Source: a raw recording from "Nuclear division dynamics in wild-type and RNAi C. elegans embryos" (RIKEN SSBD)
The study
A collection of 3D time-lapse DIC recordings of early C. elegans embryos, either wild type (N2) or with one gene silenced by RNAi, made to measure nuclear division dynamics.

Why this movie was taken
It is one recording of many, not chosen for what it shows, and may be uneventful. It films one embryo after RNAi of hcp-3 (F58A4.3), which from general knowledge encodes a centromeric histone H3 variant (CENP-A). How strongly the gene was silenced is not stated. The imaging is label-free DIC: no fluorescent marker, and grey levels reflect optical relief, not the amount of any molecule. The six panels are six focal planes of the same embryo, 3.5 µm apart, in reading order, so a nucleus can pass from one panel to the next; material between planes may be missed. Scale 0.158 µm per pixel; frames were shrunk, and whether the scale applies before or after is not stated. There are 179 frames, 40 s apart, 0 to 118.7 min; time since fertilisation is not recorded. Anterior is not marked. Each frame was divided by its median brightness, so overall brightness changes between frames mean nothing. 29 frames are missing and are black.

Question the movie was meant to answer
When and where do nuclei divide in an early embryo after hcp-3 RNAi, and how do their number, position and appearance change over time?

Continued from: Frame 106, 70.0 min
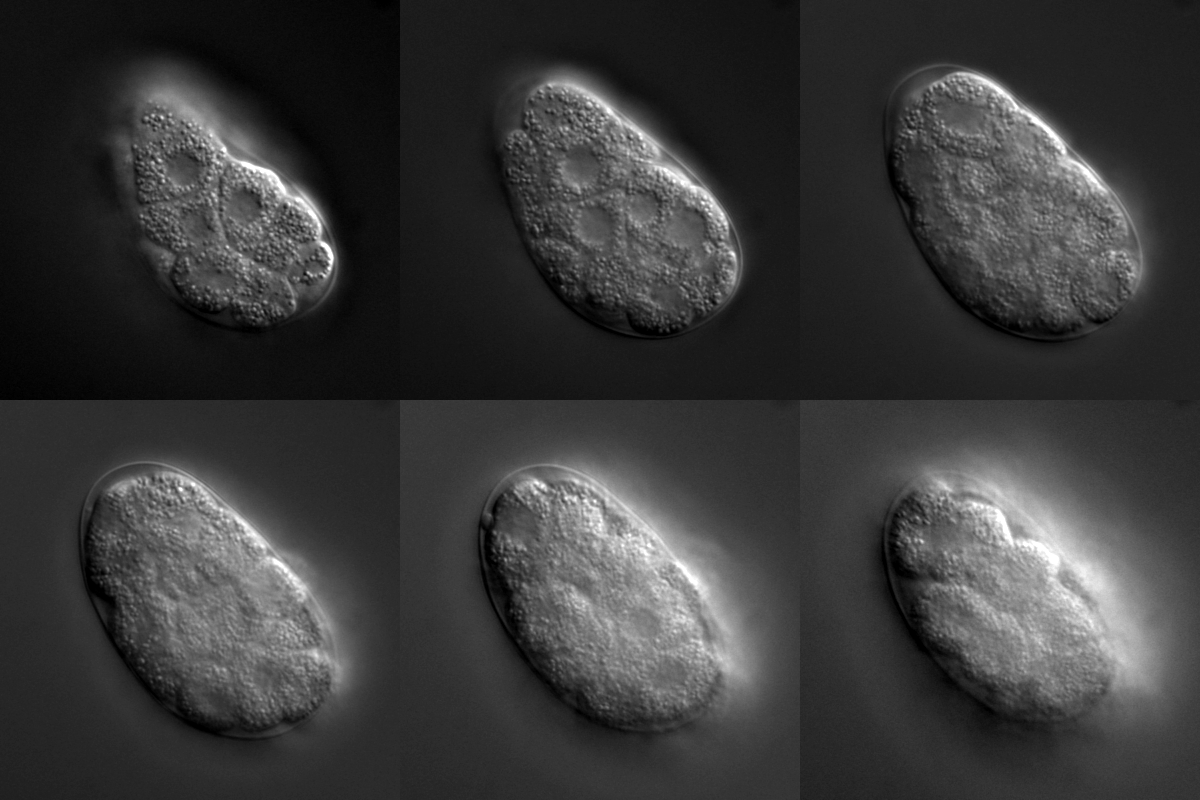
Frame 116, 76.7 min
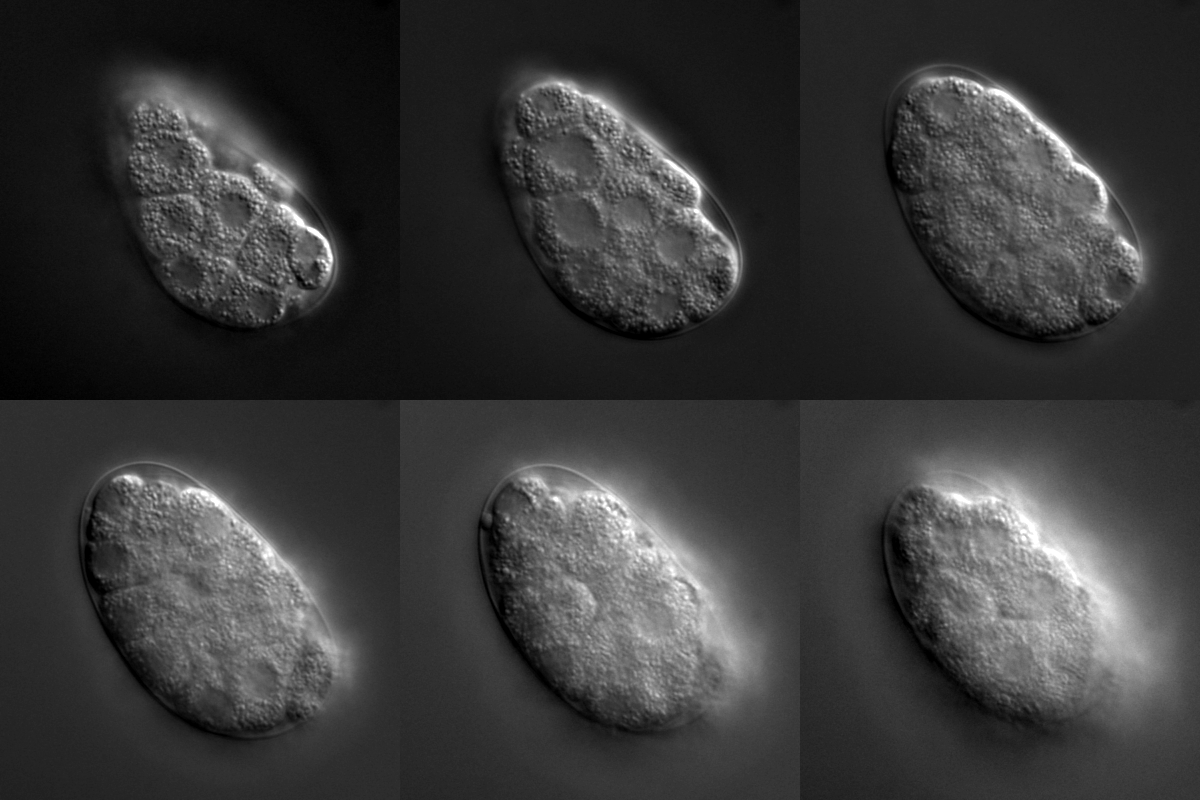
The AB lineage is probably completing its fourth round of division, roughly 17–19 min after the last, which would bring the embryo to about 24 cells. Cytokinesis was quickest early: by 71.4–72.0 min an anterior cleft had opened in the deeper planes and the surface had become scalloped. Re-adhesion and nuclear re-formation followed more slowly. By 76.7 min a boundary crosses beneath a granule-free anterior nucleus, and several deep cells show single smooth nuclear areas. Overlap prevents a full count.

The four ventral nuclei, probably those of the MS and E daughters, stay outlined while AB divides, and the two most anterior have enlarged, so these lineages remain in interphase or early prophase.

P3 has divided. From 70.7 min two small cells sit at the posterior tip, one in the shallowest plane and one in the third, and each has gained its own sharp nucleus by 74.7 min. They are probably P4 and D, although DIC cannot say which is which. I see no obvious fragmented nuclei; unequal chromosome inheritance could still escape DIC.

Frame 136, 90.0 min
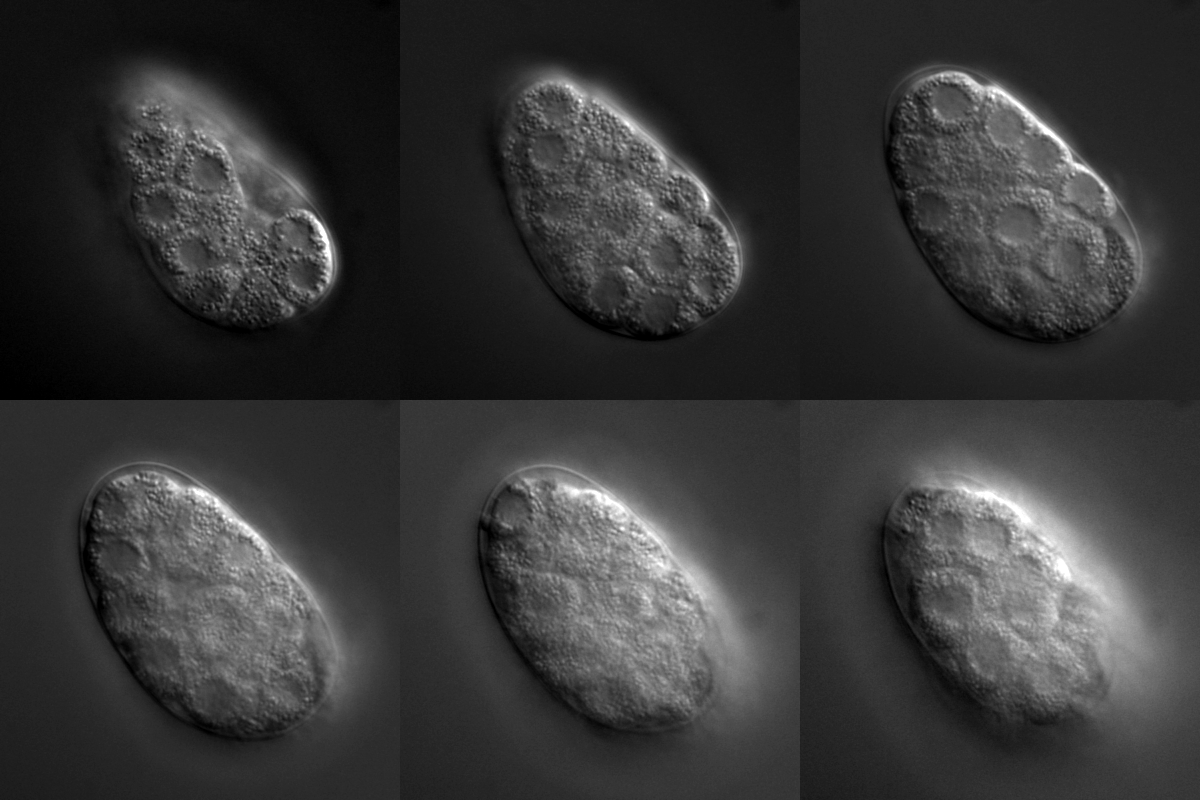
The two MS daughters have probably divided while the two E daughters stay in interphase and begin to sink inward, bringing the embryo to roughly 26–28 cells. The enlarged anterior ventral nuclei blurred from 78 min, clefts cut their cells by 79.3–80.7 min, and smaller single nuclei occupied that region by 81.4–83.4 min. A deep posterior nucleus, probably in a C daughter, lost its outline between 84.7 and 88.7 min, so C's second division has probably started.

The E daughters are probably ingressing. Both their nuclei stay sharp but move inward: they lie in the first two planes at 71–77 min, in the second until about 87 min, and in the third by 90.0 min. Over the same time a neighbouring nucleus of the MS region stays in the shallowest plane, and one at the posterior tip rises, so focus drift cannot explain this and whole-embryo rolling is unlikely. In wild-type embryos, gastrulation begins at the 26-cell stage when Ea and Ep internalise through apical actomyosin contraction (PMC3583717), which matches this stage.

Most visible AB nuclei are now sharp and single, indicating interphase after their fourth division. At the posterior tip, the nucleus of the deeper P3 daughter has risen from the third plane to the first beside its sister's, so the two neighbouring nuclei are P3's two daughters rather than one binucleate cell. Repeated orderly nuclei still argue against severe CENP-A loss.

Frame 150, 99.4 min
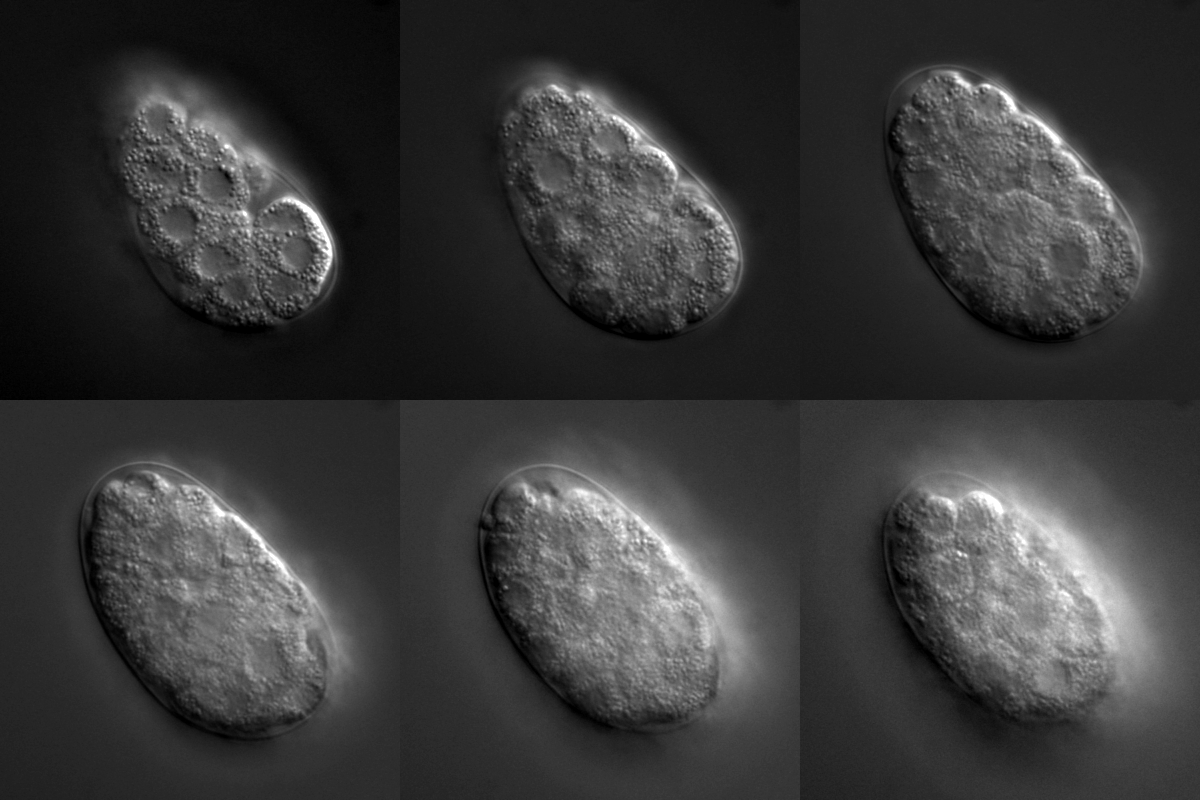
The AB descendants are in their fifth round of division, about 25 min after the fourth, so their cycle is lengthening. Their nuclei were still sharp at 93.4 min. In the deepest plane they became angular and diffuse by 96.0 min, consistent with envelope breakdown, and anterior cells were already splitting into rounded lobes from about 96 min. By 98.0 min a deep anterior cleft separated two rounded bulges and the surface became scalloped. Small round nuclei in ventral-anterior cells by 98.0–99.4 min suggest that some daughters have already re-formed theirs, though overlap prevents a count.

The E daughters have continued inward, their nuclei lying between the third and fourth planes by 97–98 min while ventral neighbours keep nuclei in the shallowest plane, which strengthens the case for ingression. The anterior one, Ea, then loses its nuclear outline between 98.0 and 99.4 min, probably entering mitosis, while Ep's nucleus stays sharp. That is close to 40 min after E divided; wild-type Ea and Ep have similarly long cycles of about 40–42 min, against 22–24 min for MS daughters (PMC4152275).

At the posterior tip, a cleft deepened against the ventral cells from 93.4 min. P3's two daughters remain undivided there, one with a prominent nucleus and one with a fainter one. No nucleus looks clearly fragmented.

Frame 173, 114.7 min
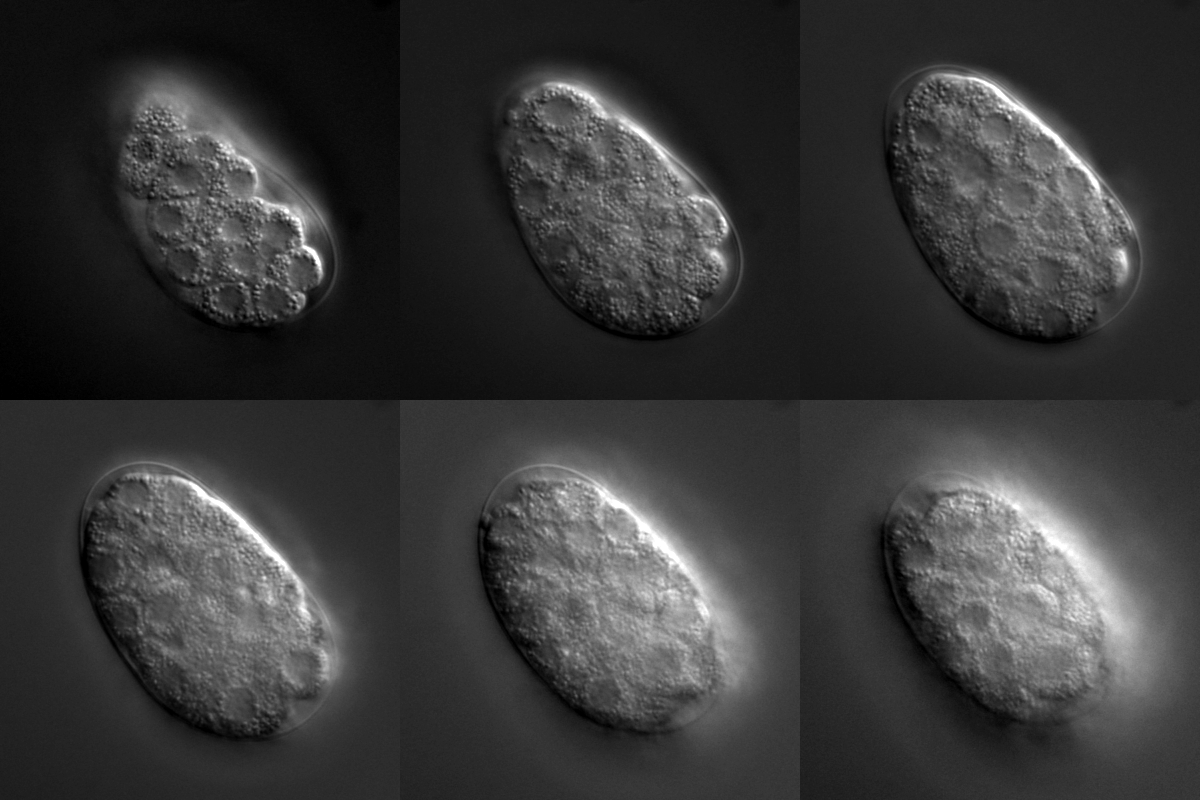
The AB descendants have probably completed their fifth division, and the E daughters, other ventral cells and a posterior cell have followed, giving an embryo of roughly 45–50 cells by inference. The anterior cleft relaxed between 102.0 and 104.7 min. By 114.7 min several small, round nuclei occupy the third plane, showing nuclear re-formation and a return to interphase across much of the AB lineage.

Ep followed Ea into mitosis: its nucleus enlarged in the third plane and lost its outline by 102–104 min, about 4 min after Ea's. From about 104 min two granule-free areas appear in the fourth plane around Ea's former place, probably her daughters' nuclei, so the endodermal cells stay inside after dividing, as expected once they have ingressed. Between 104.7 and 108.0 min several shallow ventral cells, probably of the MS lineage, split into smaller nucleated cells.

At the posterior tip, the prominent nucleus of one P3 daughter sank from the first plane to the second at about 104–106 min and then lost its outline by 111–112 min. A cleft cuts the cell's site by 112.0 min, and two small lobes remain at 114.7 min. This cell is probably D, which leaves its sister as P4.

Nuclei shrink as cells cleave without growing, but remain single and smooth. Strong CENP-A loss therefore still looks unlikely, although missing or extra chromosomes could remain hidden.

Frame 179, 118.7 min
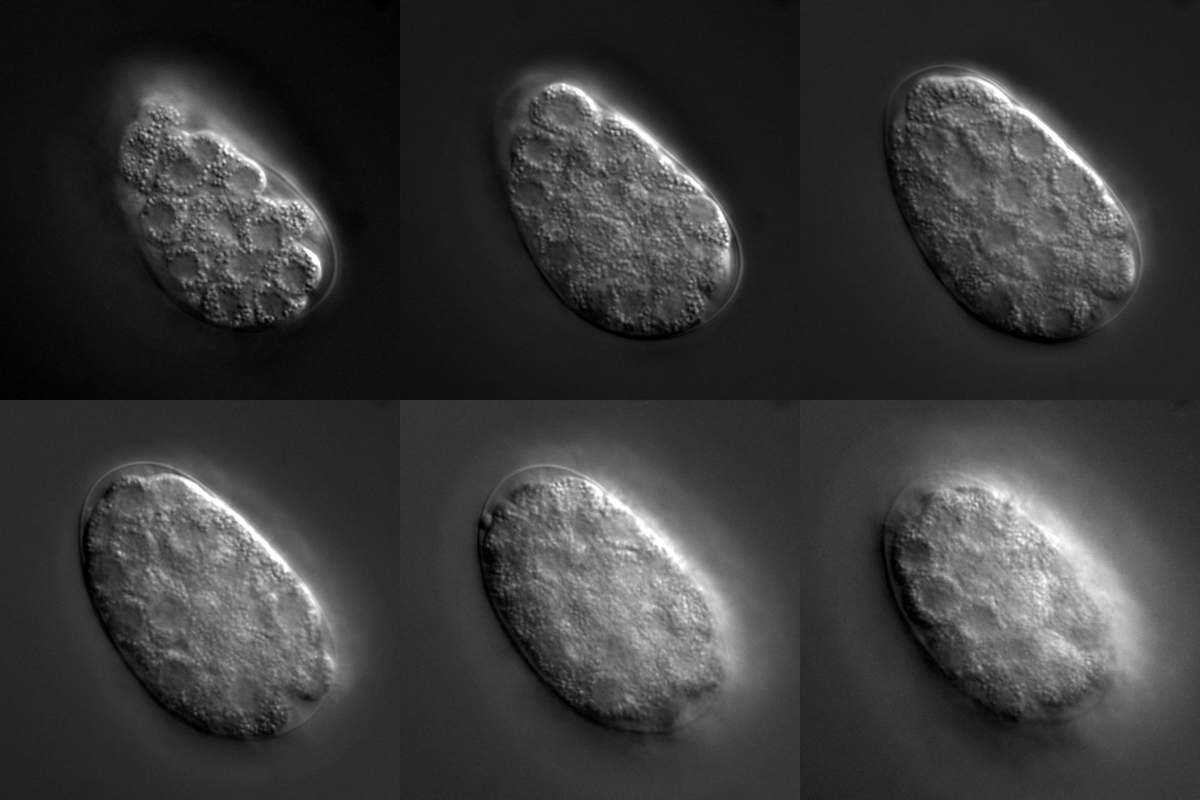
Most AB descendants remain in interphase after their fifth division. Small, single, granule-free nuclei persist in the shallow ventral cells and sharpen along the margin of the deepest plane. In the third plane the central nuclei stay about as numerous through 118.7 min; some soften, which may be movement out of focus, and no furrow marks a new wave of division.

At the posterior tip, the two small lobes stay apart in the shallowest plane, but the cleft between them flattens one plane deeper. This suits daughter cells relaxing and re-adhering after cleavage. A deep posterior cell bulges from about 116.7 min, and a notch forms in the fourth and fifth planes, suggesting mitotic rounding or shifting neighbours.

The recording ends with repeated, ordered division waves, a probable start of gastrulation by the E cells, and no visible nuclear fragments beyond ABa's earlier paired compartments. HCP-3 was therefore probably only weakly depleted, though DIC cannot exclude unequal chromosome inheritance.

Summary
The zygote partitions its cytoplasm through polarised, staggered divisions: dynein probably brings the pronuclei together, spindles position the furrows, and granule-free nuclei re-form after mitosis. The pronuclei met by 1.3 min, their envelopes broke down around 4.7 min, and the zygote cleaved into a larger AB and smaller P1 by 8.7 min. AB divided at about 21 min and P1 at 23–24 min. ABa and ABp probably cleaved across the focal planes at 35–37 min, EMS by 41 min, and P2 unequally into C and P3 by 44.7 min. AB descendants then furrowed at about 52–55, 71–76 and 95–99 min. MS and E divided at 59–61 min, C probably at 63–65 min, P3 at about 70 min and the MS daughters at 79–81 min. The two E daughters sank inward between about 77 and 97 min before entering mitosis at about 99 and 103 min. The embryo ended with roughly 45–50 cells, an inferred count. Cells rounded for mitosis and re-adhered afterwards, while their nuclei became smaller with successive cleavages.

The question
The movie answers this partly. Early nuclear divisions followed the order AB, P1, AB daughters, EMS, P2, with nuclei usually re-forming singly (0–48 min). Two nuclei at 0.0 min became four cells by 29.3 min, when ABa held paired compartments. Nuclei were distributed among seven cells at 42.7 min and became smaller and more numerous through 70.0 and 118.7 min. Later counts and positions are incomplete because cells overlap between planes. From first-mitosis minimum to second-mitosis minimum of granule-free area took about 18 min, against 19 min in one wild-type recording of the same set. Orderly divisions suggest weak HCP-3 depletion, since CENP-A loss causes chromosome segregation failure in other studies (PMC8714079). DIC shows neither chromosomes nor HCP-3, so segregation fidelity and knockdown remain unknown.

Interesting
1. ABa re-formed two separate smooth compartments by 25.3 min, which swelled, pressed together unequally by 29.3 min, and merged or lost their partition only after 32.0 min, just before envelope breakdown. They could be separately wrapped chromatin from mild missegregation or, less likely, an incorporated polar body. I am confident of the appearance, but not its cause. Histone–mCherry with a GFP-tagged nuclear pore protein, compared with controls, would test this.

2. Both E-daughter nuclei moved about two focal planes (roughly 5–7 µm) inward while an MS-region neighbour stayed shallow, and they divided about 40 min after E did. The stage matches wild-type gastrulation (PMC3583717) and the delay matches the wild-type E cycle (PMC4152275). My confidence in the inward movement is good, but ingression also needs the cell surface to close over, which DIC does not show clearly. A membrane marker with tagged myosin would test this.

3. Intervals between AB-lineage divisions lengthened from about 14 to 17, 19 and 25 min as nuclei shrank. Changing cell-cycle regulator levels or nuclear-to-cytoplasmic ratio could contribute. I am fairly sure of the trend, not its cause. Automated lineaging in wild-type and altered-size embryos, with replication and mitotic reporters, would test this.

